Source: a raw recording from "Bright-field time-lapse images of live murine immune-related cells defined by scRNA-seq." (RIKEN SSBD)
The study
The depositors filmed single live mouse cells, then isolated them with an automated cell picker and profiled them by single-cell RNA sequencing, which gave each cell its type. One set covers three cell lines (T cell, leukemia, hematopoietic progenitor), the other primary blood CD4+ T, CD8+ T and B cells.

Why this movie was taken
It is one of many recordings in a collection linking live-cell images to sequencing-defined type; it was not chosen for any event and may be uneventful. This cell was typed as leukemia line; that the lines were imaged as a mixture is inferred from the file name. No treatment, stimulus or control is recorded; medium, temperature and substrate are unknown. Greyscale bright field, 20x, one focal plane, no reporter: brightness is optical contrast and depends on focus. 30 frames, 1 min apart, 0 to 29 min. The 32 x 32 µm crop was enlarged 4x (0.08 µm per pixel as shown), so fine detail is limited. It appears re-centred on the cell in each frame, so travel cannot be read and neighbours or debris may shift. Any other cell in view is of unknown type.

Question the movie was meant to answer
What do the shape, outline and internal texture of this cell look like, and do they change over 29 minutes?

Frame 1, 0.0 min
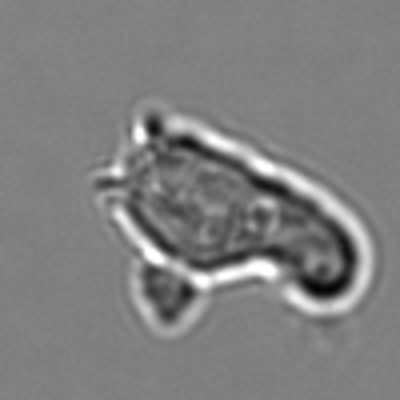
This is a single living mouse leukemia-line cell, typed afterwards from its RNA. Such blood-derived cells have no rigid wall: cortical actin and myosin set their shape, actin polymerisation pushes protrusions out, and contraction rounds or retracts them. In other migrating leukocytes, this machinery often separates a spreading front from a contractile rear, the uropod. With no stimulus recorded, the movie probes the cell's baseline shape and internal texture, and whether they change over half an hour.

The cell is already strongly polarised rather than resting as a sphere. It stretches about 23 µm, with a broad body that narrows into a smooth, curved, blunt lobe, while the opposite end bears two short, thin projections. A small wedge-shaped flank lobe is probably a lateral protrusion, though an adherent fragment is possible. The wide body probably houses the nucleus, but its boundary is unclear among the mottled contrast; the ring-like structure near the neck may be a vacuole or vesicle cluster. The continuous, sharp outline gives no obvious sign of lysis. The blunt lobe could be an advancing front or a contractile rear, and the thin projections could be retraction fibres or exploratory extensions; one frame cannot decide.

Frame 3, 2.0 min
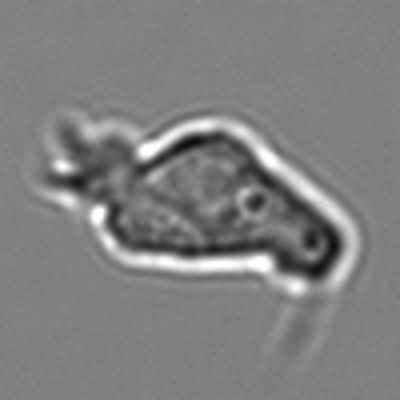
The cell is remodelling its cortex within minutes, and its two ends behave differently. At the broad end, the first short projections gave way by 1 min to a tapered tip with a faint thin margin. By 2 min, forked, low-contrast lobes had extended about 5 µm from that end. Such rapid replacement fits actin-driven protrusion, so this end is now the better candidate for the front, and the early projections look less like retraction fibres.

The blunt lobe persists at nearly the same width, about 5-6 µm, and a faint streak leaves its tip more clearly than at 0 min. It is probably a contractile, uropod-like rear, with the streak perhaps a membrane tether or an out-of-focus extension. Over these 2 minutes the broad end's edge advanced about 5 µm while the blunt tip shifted only about 1 µm, so the cell is extending mainly at the broad end.

The flank lobe was gone by 1 min, favouring resorption, though detachment of a fragment remains possible. The ring near the neck persists as a round, dark-centred body, with a similar one in the lobe tip. Both are probably vacuoles or large granules, sharpened partly by focus.

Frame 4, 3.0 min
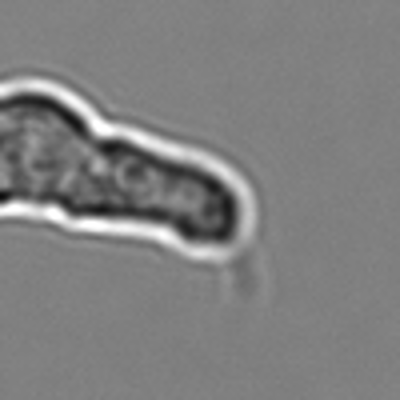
The cell has stretched out along its axis while moving toward its broad end, drawing the tapering side of its body into a long, nearly parallel-sided tail. The bulge of the broad body now sits about 5-6 µm farther from the blunt tip, and a shallow waist separates it from the narrower segment. The round vacuole- or granule-like bodies remain in this segment, slightly farther apart than before and with softer edges, so the cytoplasm probably lengthened around them; focus may explain the softer edges.

The crop itself jumped about 5 µm toward the rear, so the broad end is cut off. Allowing for that jump, the blunt tip moved forward by about 3-4 µm, the body near the neck by about 5 µm and the bulge by about 10 µm. Stretching by a faster front over a following rear fits this gradient; active extension of the blunt end would have carried its tip the other way. This supports the broad end as the front, with the rear perhaps held back by adhesion, perhaps squeezed by actomyosin. The faint streak at the tip has shortened by roughly half, as a retracting tether might, though defocus is possible. The fate of the forked lobes is unknown.

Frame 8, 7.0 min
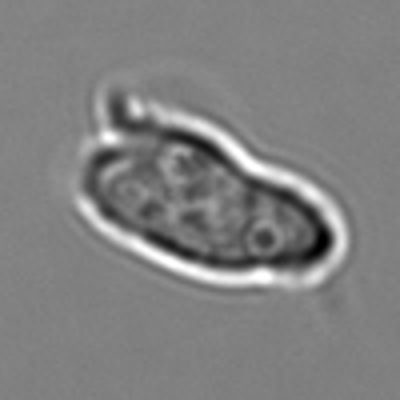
The cell goes through a rapid cycle of protrusion and withdrawal, turning its broad end before pulling itself compact. Ruffles appear on that end's flank at 4 min and are gone at 5. By 6 min a broad, ragged sheet projects almost at right angles to the tail, bending the whole cell; at 7 min only a short stub and a faint veil remain on an oval about 20 µm long. Actin polymerisation probably built the sheet, and disassembly plus actomyosin contraction probably withdrew it, though some may now lie out of focus.

The blunt rear slides another 2-3 µm forward by 5 min, then falls back about 2 µm as the front withdraws, so the advance toward the broad end stalls. Repeated protrusion still marks that end as the front; the blunt end keeps its smooth, uropod-like form. Its streak became two thin extensions by 5 min and then mostly faded, which is more complicated than a single retracting tether.

One dark-centred body persists in the tail, as expected of a stable vacuole or granule, and shifts about 5 µm rearward between 5 and 7 min with the withdrawing contents. A sharp 5 µm sphere appears only at 4 min: perhaps a macropinosome, or a bleb seen through the cell.

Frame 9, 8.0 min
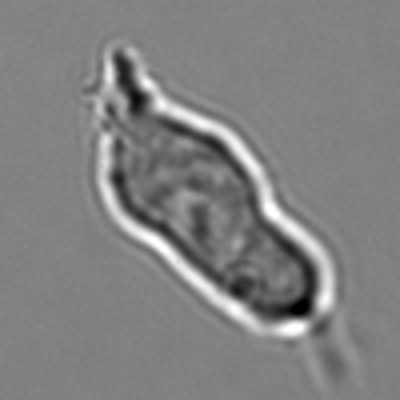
The cell has lengthened again and lined up behind its surviving protrusion. The stub left from the withdrawn sheet is now a dense, tapered projection about 5 µm long, with fine spikes beside it, and the body's long axis has swung roughly 25° toward it. Renewed actin polymerisation probably drives this outgrowth. The front swept about 9 µm while the rear shifted only about 2 µm, so the cell pivoted about a nearly stationary rear, as it would if that end were attached; the protruding front probably supplied the pull.

A waist now separates the body from the blunt rear lobe, as actomyosin contraction, or resistance from a bulky nucleus, might produce. A broad, faint extension at least 5 µm long leaves that lobe, where only a trace was visible at 7 min. The earlier fading may therefore have been partly loss of focus; a tether stretched again or a newly grown tail process would also fit.

The round rear body now lies against the flank with a less complete ring. It has moved about 3 µm forward and across the narrowing rear, and perhaps in depth as well.

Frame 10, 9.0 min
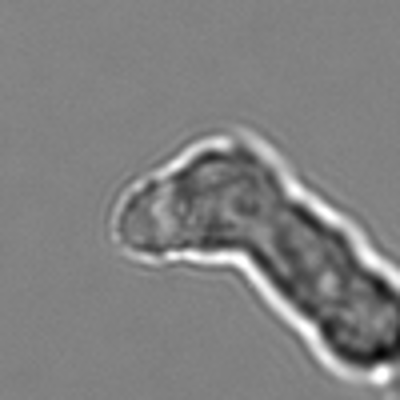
The cell has replaced its leading protrusion and is turning again. The dense, spiked projection of 8 min is gone as a distinct process, and a broad, smooth, low-contrast lobe now extends from one side of the front, bending the cell by roughly 50-60°. The rear keeps nearly its earlier orientation, so steering by the front fits better than a pivot about the rear. The projection therefore did not set a lasting direction. A small corner with a broken edge on the outer bend may be its remnant.

Actin polymerisation probably drives the new lobe, perhaps helped by cytoplasm pushed forward as actomyosin squeezes the trunk, which has narrowed from about 11 to 8 µm. Passive stretching against an attached rear could also thin it.

Mottled contents, with a round dark-centred body, fill the base of the lobe, but the tip is smoother, suggesting that bulky organelles lag behind. Whether that body is the earlier rear vacuole cannot be told. The rear tether lies largely outside the crop.

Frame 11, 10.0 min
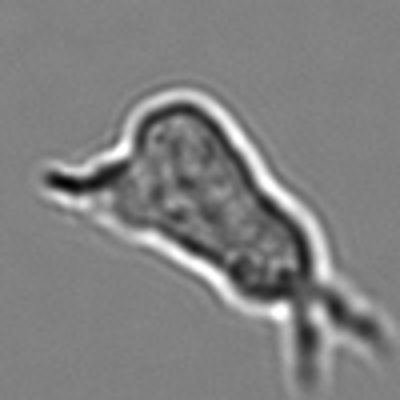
The cell has drawn in most of its broad lobe within a minute, leaving a thin process on that side while the main body straightens into a wedge about 18 µm long. The lobe's contents probably flowed back as actin disassembled and the cortex contracted, because the front is now a smooth, rounded dome and the body has thickened again to about 10-11 µm. On the lobe's side, a dense process about 7 µm long and 1-2 µm wide remains, with a faint web at its base. It lies along the edge of the space the lobe had filled, so it is probably the lobe's collapsed remnant or a sheet seen edge-on; a new protrusion in the same place is possible. The cell therefore still has a foothold in that direction although its bulk has left it.

The rear bears two diverging processes, each about 6-7 µm long or more, from nearly one point. They probably correspond to the pair at 5 min, which left the cell within about 2-3 µm of the same place, and may be tethers to two attachment sites; the crop had mostly hidden this region, so they need not be new. A round, dark body persists on the rear flank, consistent with a stable vacuole or granule.

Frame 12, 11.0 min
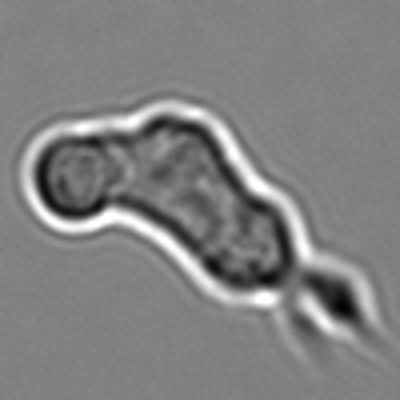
The cell has inflated a rounded front in the direction of its earlier lobe. Exactly where the thin side process stood, a smooth, nearly spherical lobe about 6 µm across now caps a neck about 5-6 µm wide. The old dome has sunk to a shoulder and the broad trunk has narrowed from about 10-11 to 8-9 µm, as expected if cytoplasm moved into the new front, while the rear has hardly shifted.

Actomyosin squeezing probably helped inflate this lobe: its roundness and lack of coarse contents fit a bleb-like protrusion better than a ruffled sheet. In other cells, blebs grow within tens of seconds [PMC9337749], fast enough to appear whole between these frames. Actin-driven growth, or the process thickening and rounding up, remains possible. The curved boundary at its base could be an internal membrane or residual cortex, but optical rings from a sphere could mimic it.

At the rear, one extension has gathered into a dense spindle, perhaps by retraction, while the other has faded, partly perhaps through defocus. The mottled, organelle-rich trunk stays behind the smoother lobe.

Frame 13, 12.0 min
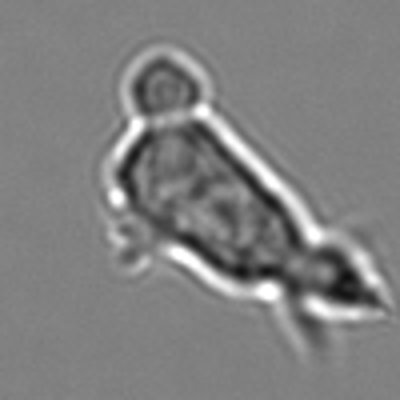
The cell has withdrawn its spherical lobe and opened a new front on the old dome, at the opposite shoulder and roughly 80° away, while its trunk and rear stay in place. The contents of the old lobe probably drained back, because the trunk has thickened slightly, from about 8 to 9 µm, while its axis barely moved. The flank where the lobe stood is smooth again. A ragged, roughly 3 µm knob now sits on that flank about 7-8 µm nearer the rear than the lobe had been, so it is probably a separate small ruffle; a shrunken remnant carried rearward is less likely.

The new lobe, about 5 µm across, is again poor in coarse contents but more angular, with a weaker rim; it may be thinner or at another height. A bright band crosses its base. A similar boundary under two successive lobes fits residual cortex beneath a bleb, but a step in thickness would look the same.

At the rear, the dense spindle has broadened into a sharp-tipped cone joined openly to the trunk. Cytoplasm pushed backward as the old lobe emptied could have filled it, or the process may have shortened and thickened. The second extension stays faint.

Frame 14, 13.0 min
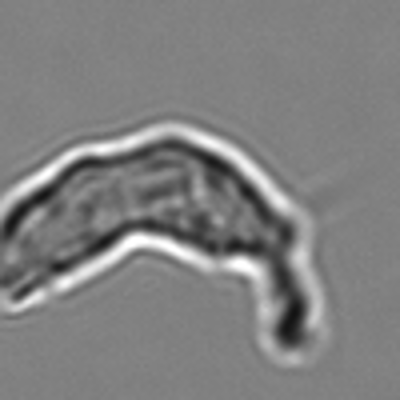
The cell has bent far more of its body into a new direction, stretching into an arc more than 25 µm long that runs out of the crop at the front. Its front half now bends roughly 60° toward the flank that carried the ragged knob and passes over the place where that knob stood, and mottled contents extend into it, so bulk cytoplasm has followed the protrusion this time. The lobe on the opposite shoulder has gone. Actin-driven extension of the front, with actomyosin squeezing the trunk to about 8 µm, probably produced this shape. Streaks along the trunk fit contents drawn out by stretching. The rear half of the trunk has hardly moved, so the front has again swung about a held rear.

At the rear, the broad cone has given way to a dense, blunt tail about 8-9 µm long, sharply angled to the trunk. It occupies nearly the position of the fainter neighbouring extension, so cytoplasm probably filled that process; the cone swinging round is less likely but possible. A faint streak beside it may be a residual tether.

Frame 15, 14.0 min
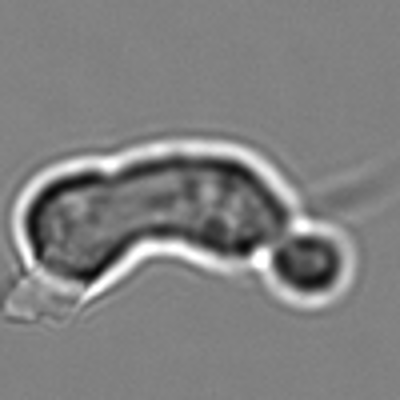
The cell is holding its turn for a second minute, now with a broad, thin sheet at its front. This sheet, about 5 µm wide, has a ragged edge and very low contrast, as expected of an actin-driven lamella too thin for bulky organelles. It resembles the sheet at 6 min more than the rounded, bleb-like lobes. Mottled contents fill the bent front body right up to the sheet's base, supporting my view that bulk cytoplasm has followed this turn. A shallow notch on the outer bend may be a local cortical constriction or the seam between the old trunk and the new front.

At the rear, the blunt tail has rounded into a knob about 5-6 µm across. Cortical tension probably shortened it, perhaps while trunk contraction pushed cytoplasm in. Its neck appears open, about 3-4 µm wide, so nothing shows pinching-off or division. The streak beside it is clearer and separate from the knob, consistent with a persistent tether, though focus could contribute.

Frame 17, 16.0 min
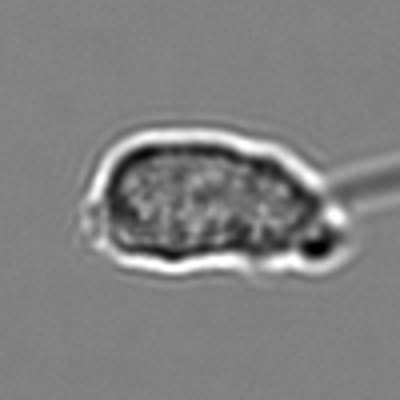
The cell has straightened out of its turn, withdrawing its front first and then taking most of the rear knob back into the body. By 15 min the broad sheet is gone and the outer bend is scalloped, as cortex might wrinkle when the surface shortens faster than membrane is removed. The knob meanwhile swells from about 5 to 6-7 µm and its neck widens, without leaving its place. Contraction at the front probably pushed cytoplasm rearward, into a region of weaker cortex.

By 16 min only a dense, 2-3 µm nub remains of the knob, still at the same site, and the body is a nearly straight oval about 10 µm wide, so contents probably flowed back through the open neck. This further argues against division or pinching-off. A small ragged margin at the front could be a sheet remnant or new ruffling.

The rear process looks wavy at 15 min but straighter and broader at 16, perhaps a tether slackening and then tightening, though focus could contribute. The interior is now finely mottled, and the rear vacuole cannot be identified.

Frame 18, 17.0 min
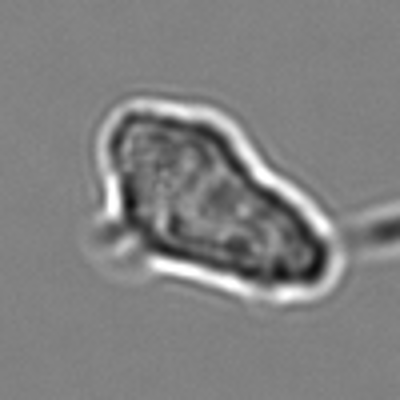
The cell has resorbed the last of its rear knob and rebuilt a smooth, uropod-like rear while its front swells into a broad dome. In place of the dense nub is a rounded lobe, so the nub probably merged into it as cortical tension smoothed the surface, completing the retraction. The body is again a wedge, about 11 µm wide in front and narrower behind, with one flank drawn in, perhaps by local actomyosin contraction or by resistance from the nucleus. Its axis has swung roughly 30°: the front moved about 7-8 µm sideways while the rear shifted less than 2 µm, so the cell pivoted about its rear, the end that carries the long process. Attachment there would explain this.

The small ragged margin has become a faint, thin flap about 4 µm across on the dome's opposite shoulder. It is probably new actin-driven ruffling, since a mere remnant should have shrunk, though focus could exaggerate it. The cell therefore has no single settled leading edge.

The rear process persists, fainter at its base. A dark, roughly 2 µm body reappears in the rear half, but whether it is the earlier vacuole cannot be told.

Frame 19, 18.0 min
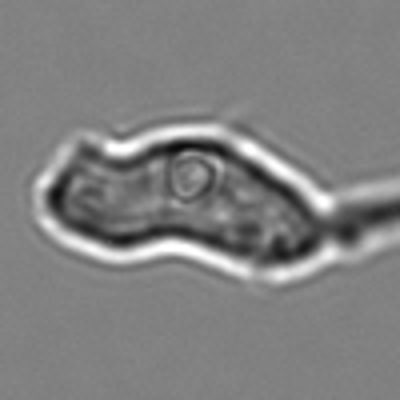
The cell has extended its front again, turning the broad dome into a blunt lobe about 7-8 µm wide and lengthening from roughly 20 to 23 µm. The thin flap is gone, replaced or absorbed as the lobe grew; only a small corner remains, on the other shoulder. Actin polymerisation probably drove the advance, while contraction around the new waist may have pushed cytoplasm forward. The rear half keeps its 2 µm dark body and a neighbouring dark patch, so this part changed less than the front.

The rear lobe now tapers straight into its process, which is dense at its base. A tether pulled tight, or cytoplasm entering it, could produce this, although better focus would also strengthen it. It now looks more substantial than a simple membrane tether.

A sharp ring about 4 µm across appears beneath one flank, resembling the 4 min sphere. It could be a macropinosome, a vacuole coming into focus, or a bleb seen through the cell; its position away from the former flap gives no support for uptake there.

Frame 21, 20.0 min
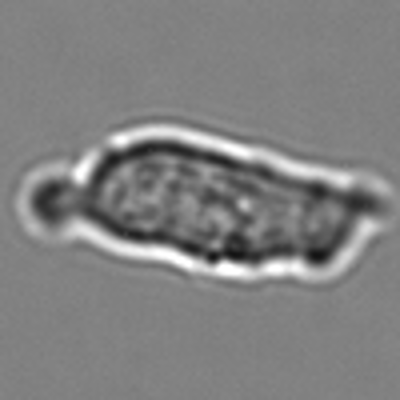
The cell has pushed cytoplasm into its former rear while drawing its front back, a redistribution that could begin a reversal of polarity. At 19 min mottled contents fill a segment about 5-6 µm wide, flaring at the crop edge, where only a dense, thin process stood; the process was therefore wide enough, or extensible enough, to admit cytoplasm, and was more than a bare membrane tether. By 20 min the old rear is broad and angular with a short stub. Dark granules near the rear tip appear to keep their place within about 2 µm while the body's rear margin moves about 6 µm beyond them, so the new segment grew past them.

Actin-driven extension or contraction squeezing cytoplasm rearward could do this. The body's front edge retreats about 4 µm over the same 2 minutes, which favours contents being squeezed from front to rear. It leaves a dense knob about 4 µm across on a narrower neck, standing where the front tip had been: probably a remnant of that front, though a bleb there is possible.

A small flank nub at 19 min is gone by 20. The 4 µm ring persists softly with a dark centre at 19 min, apparently 3-4 µm farther rearward, favouring an internal vacuole carried with the contents over a brief bleb, but cannot be identified at 20.

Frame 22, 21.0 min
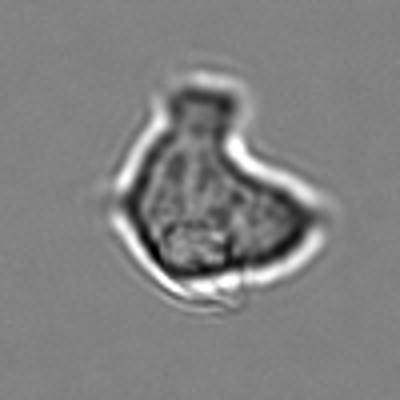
The cell has pulled in both of its ends and opened a third front on its flank, so the rearward shift of cytoplasm did not become a lasting reversal of polarity. The body shortens from about 28 to 16 µm and becomes three-cornered. The knob is reduced to a small point at the place where its neck had been, and the opposite end to a smooth taper that ends where the rear lay before it was filled; actomyosin contraction would produce both. A blunt, flat-ended process about 5 µm wide now stands nearly at right angles to the old axis. It rises from the middle of the flank, about 10 µm or more from the knob, so it is probably a new protrusion and not the knob swung round.

Streaks in the body converge on its base while its tip stays smooth, which fits cytoplasm being drawn or squeezed into it, with bulky organelles lagging. On the opposite side, a dark, broken line encloses a region about 5 µm across. It may be a membrane fold, a vacuole cluster or part of the nuclear edge. The thin, ragged contour outside that flank could be a slack membrane fold left by the shortening.

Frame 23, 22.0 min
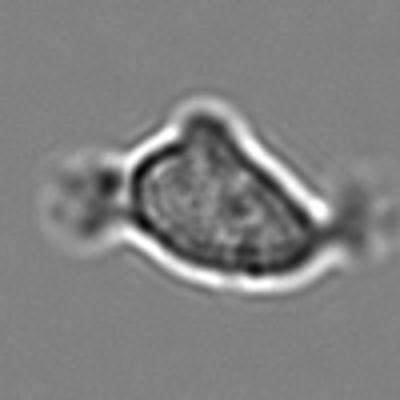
The cell has largely withdrawn its flank front and now spreads at both ends of its long axis, so the third front of 21 min lasted no longer than the earlier ones. The blunt process has shrunk from about 4 µm to a rounded bump of 2-2.5 µm, probably as its actin disassembled and the cortex contracted. Meanwhile, the two tips, nearly bare a minute ago, carry faint, uneven extensions: one about 7 µm long with darker patches, joined to the body by a narrow base, the other at least 5 µm long and reaching the crop edge.

Their low contrast fits thin actin-driven sheets, the patches perhaps being ruffles, although spread tails or processes returning to focus could look similar. Two opposed extensions suggest unresolved competition between fronts.

The trunk remains about 15 µm long and keeps the mottled organelles. The broken line within it and the loose outer contour have vanished, favouring a transient membrane fold over a stable organelle boundary, though a focus shift is possible.

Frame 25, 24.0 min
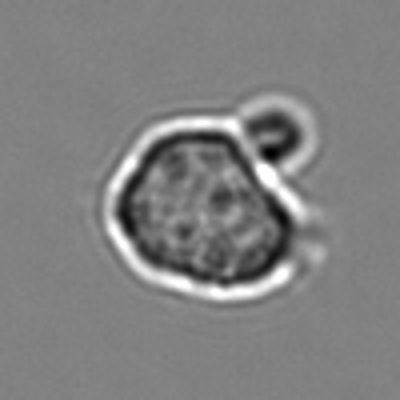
The cell has withdrawn most of its two opposed extensions and gathered itself into the most compact form so far, about 14 by 12 µm. At 23 min one end had condensed into a dense knob about 3 µm across, while the other carried a process about 4 µm wide past the crop edge, with a faint side branch. By 24 min the knob is gone and only a faint stub marks the process. Actomyosin contraction probably pulled both in, returning their contents to the body.

The flank bump had already merged into a broad shoulder by 23 min. A rounded lobe about 4-5 µm across now sits there, between the shoulder and the stub. It could be a new bleb, with cytoplasm driven through weakened cortex, or the collapsed tip of the process folded back. The bright line at its base could be cortex or overlapping optical edges, so continuity with the body is unproven.

The knob's sharp outline makes my thin-sheet reading at 22 min less secure: that extension may have been a thicker process out of focus.

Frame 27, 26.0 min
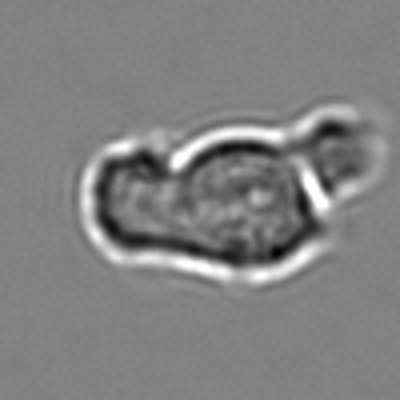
The cell has left its compact state by protruding in three directions at once, then filling one protrusion with its body. At 25 min the flank lobe has broadened to about 9 µm and opens into the trunk, so the continuity I called unproven at 24 min is now well supported. The faint stub beside it has become a dense knob, and a low-contrast lobe about 6 µm across has appeared at the opposite end.

By 26 min mottled cytoplasm occupies a sharply outlined segment about 9 µm wide at that opposite end. Actin polymerisation or blebbing probably opened the space, and contraction elsewhere may have driven contents in. Among the competing protrusions, this one is winning for now. The flank lobe has shrunk to about 6 µm, and the knob is reduced to a faint trace or has merged with the lobe.

A notch separates the new segment from a rounded region with faint curved contours, perhaps the nucleus resisting passage. A ringed dark body, clear at 25 min, is probably a vacuole; only a vague patch remains at 26.

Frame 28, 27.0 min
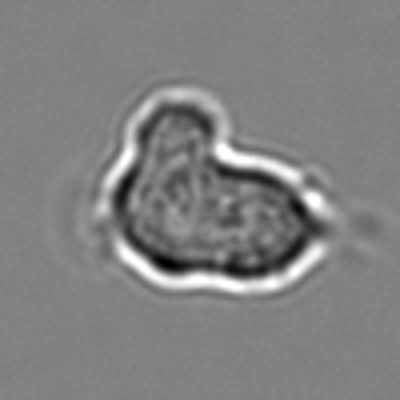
The cell has withdrawn its flank lobe and opened a new front to the side. The segment that filled at 26 min has kept its cytoplasm and merged broadly with the trunk, but a smooth, rounded lobe about 6 µm across and 5 µm long now rises from it, roughly at right angles to the body axis. It stands where the notch and a small ragged tuft had been, and the end of the segment itself has stayed in place, so the lobe is a new protrusion and the segment has not swung round. Contraction of the old lobe may have helped drive contents forward.

Faint streaks run from the trunk into the lobe's open base, as flowing cytoplasm or folded membrane might produce. Nested curves below could be the nucleus having moved past the notch, which now looks less like a fixed constriction.

The opposite end has become a pointed, uropod-like taper with a faint patch beyond it, probably a residual process out of focus. A very faint contour beyond the former front could be a thin sheet or an optical fringe.

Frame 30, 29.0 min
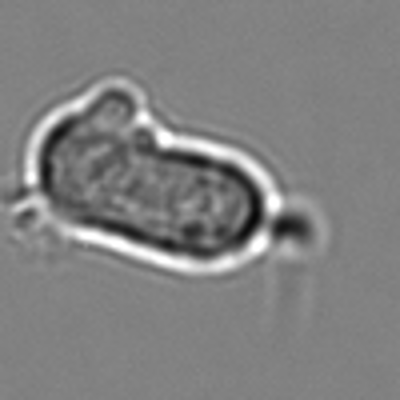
The cell has withdrawn its sideways lobe, put out a ruffled front closer to its axis and then filled that end with cytoplasm. At 28 min a ragged, low-contrast extension about 6 µm wide, probably an actin-driven sheet, stands about 7-8 µm from where the lobe had been. By 29 min mottled contents occupy a smooth, broad end there, as contraction elsewhere could produce. A bump about 4 µm wide on its shoulder may be a new bleb, since no lobe remained there at 28 min, and a small ragged process marks the other corner.

The opposite end extends a process at least 5 µm long at 28 min, then rounds up beside a dense knob about 3-4 µm long, probably that process retracting. The faint streaks beyond could be a tether. Dark bodies near this end fit persistent vacuoles or granules.

Across 29 minutes, this cell kept remodelling its outline without a lasting front, and showed no division or lysis. Its process-bearing rear was far steadier: from 4 min on, its base stayed within about 5 µm of one place, apart from the filling at 19-20 min. The cell therefore probes around a held rear and makes little sustained headway.

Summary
This leukemia-line cell behaved as a restless, amoeboid cell that rebuilt its front repeatedly around a nearly fixed rear. Actin polymerisation probably pushed out thin ragged sheets (6, 14 and 28 min), while actomyosin pressure probably inflated rounder, bleb-like lobes (11 min). Most were withdrawn within a minute or two, probably by contraction, and the mottled, organelle-rich cytoplasm sometimes followed.

At 0 min the cell was polarised, about 23 µm long, with a broad end and a smooth, uropod-like lobe. From 2 to 5 min it stretched and its rear slid about 6 µm toward the broad end; this was its only clear advance. It then pivoted and bent about the rear: bent at 9 min, straightened at 10, and arced at 13-14 min with a rounded rear knob that was taken back by 16-17 min. At 19-20 min cytoplasm filled the rear process while the front drew back, but both ends were pulled in by 21 min, when the cell was three-cornered. It was most compact, about 14 by 12 µm, at 24 min. Three competing protrusions followed at 25 min. By 29 min it was elongated again, with a filled broad end and a dense knob opposite.

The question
The movie answers the question clearly for shape and outline, and partly for texture. The cell ranges from elongated (0 min) to bent (9 and 14 min), three-cornered (21 min), compact (24 min) and elongated again (29 min). Its outline alternates between smooth, sharp body edges and faint ragged sheets, rounded lobes or thin processes, changing substantially within a minute.

The interior stays mottled, with round dark or ringed bodies that are probably vacuoles or granules, while new protrusions are often smoother (9, 11 and 14 min). Texture does change between frames, but one focal plane cannot separate moving organelles from focus, and no body or nuclear edge could be tracked throughout. The faint, unchanging background pattern lets the crop's jumps, of up to about 11 µm, be removed, so relative travel can be read if the dish itself did not drift. This behaviour is not shared by every cell of the line: of three other leukemia-line recordings, two stayed nearly round for 29 minutes, and one ruffled repeatedly beside a dark round body.

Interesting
1. A held rear with short-lived fronts. From 4 min the base of the rear processes stayed within about 5 µm of one place, apart from the filling at 19-20 min, while the front swept over more than 25 µm. Even filling with cytoplasm did not secure a direction (13-16 min). I am confident of this contrast but not of its cause. Attachment is likely: in neutrophils, poor RhoA- and myosin-driven tail contraction leaves the uropod unretracted and the body elongated [PMC3808352]. Weakly stabilised front polarity could add to it. Imaging adhesion sites with actin and myosin reporters on adhesive versus non-adhesive substrates, with and without a chemoattractant gradient, would test this.

2. Two protrusion types. Ragged sheets and rounded lobes may reflect actin-driven growth and pressure-driven blebbing in one cell. My confidence is moderate, since thickness and focus affect both looks, and blebs grow in tens of seconds [PMC9337749], faster than these frames sample. Imaging membrane and F-actin every few seconds, with Arp2/3 or myosin II inhibitors, would distinguish them.

3. Rear processes that fill and empty. The knob rounded at 14 min, swelled at 15 and emptied by 16-17 min without leaving its place, which argues against pinching-off; the neighbouring process filled at 19-20 min and emptied by 21. I am fairly sure of this exchange and unsure whether front contraction drives it. Three-dimensional membrane imaging with a cytoplasmic volume marker would test it.

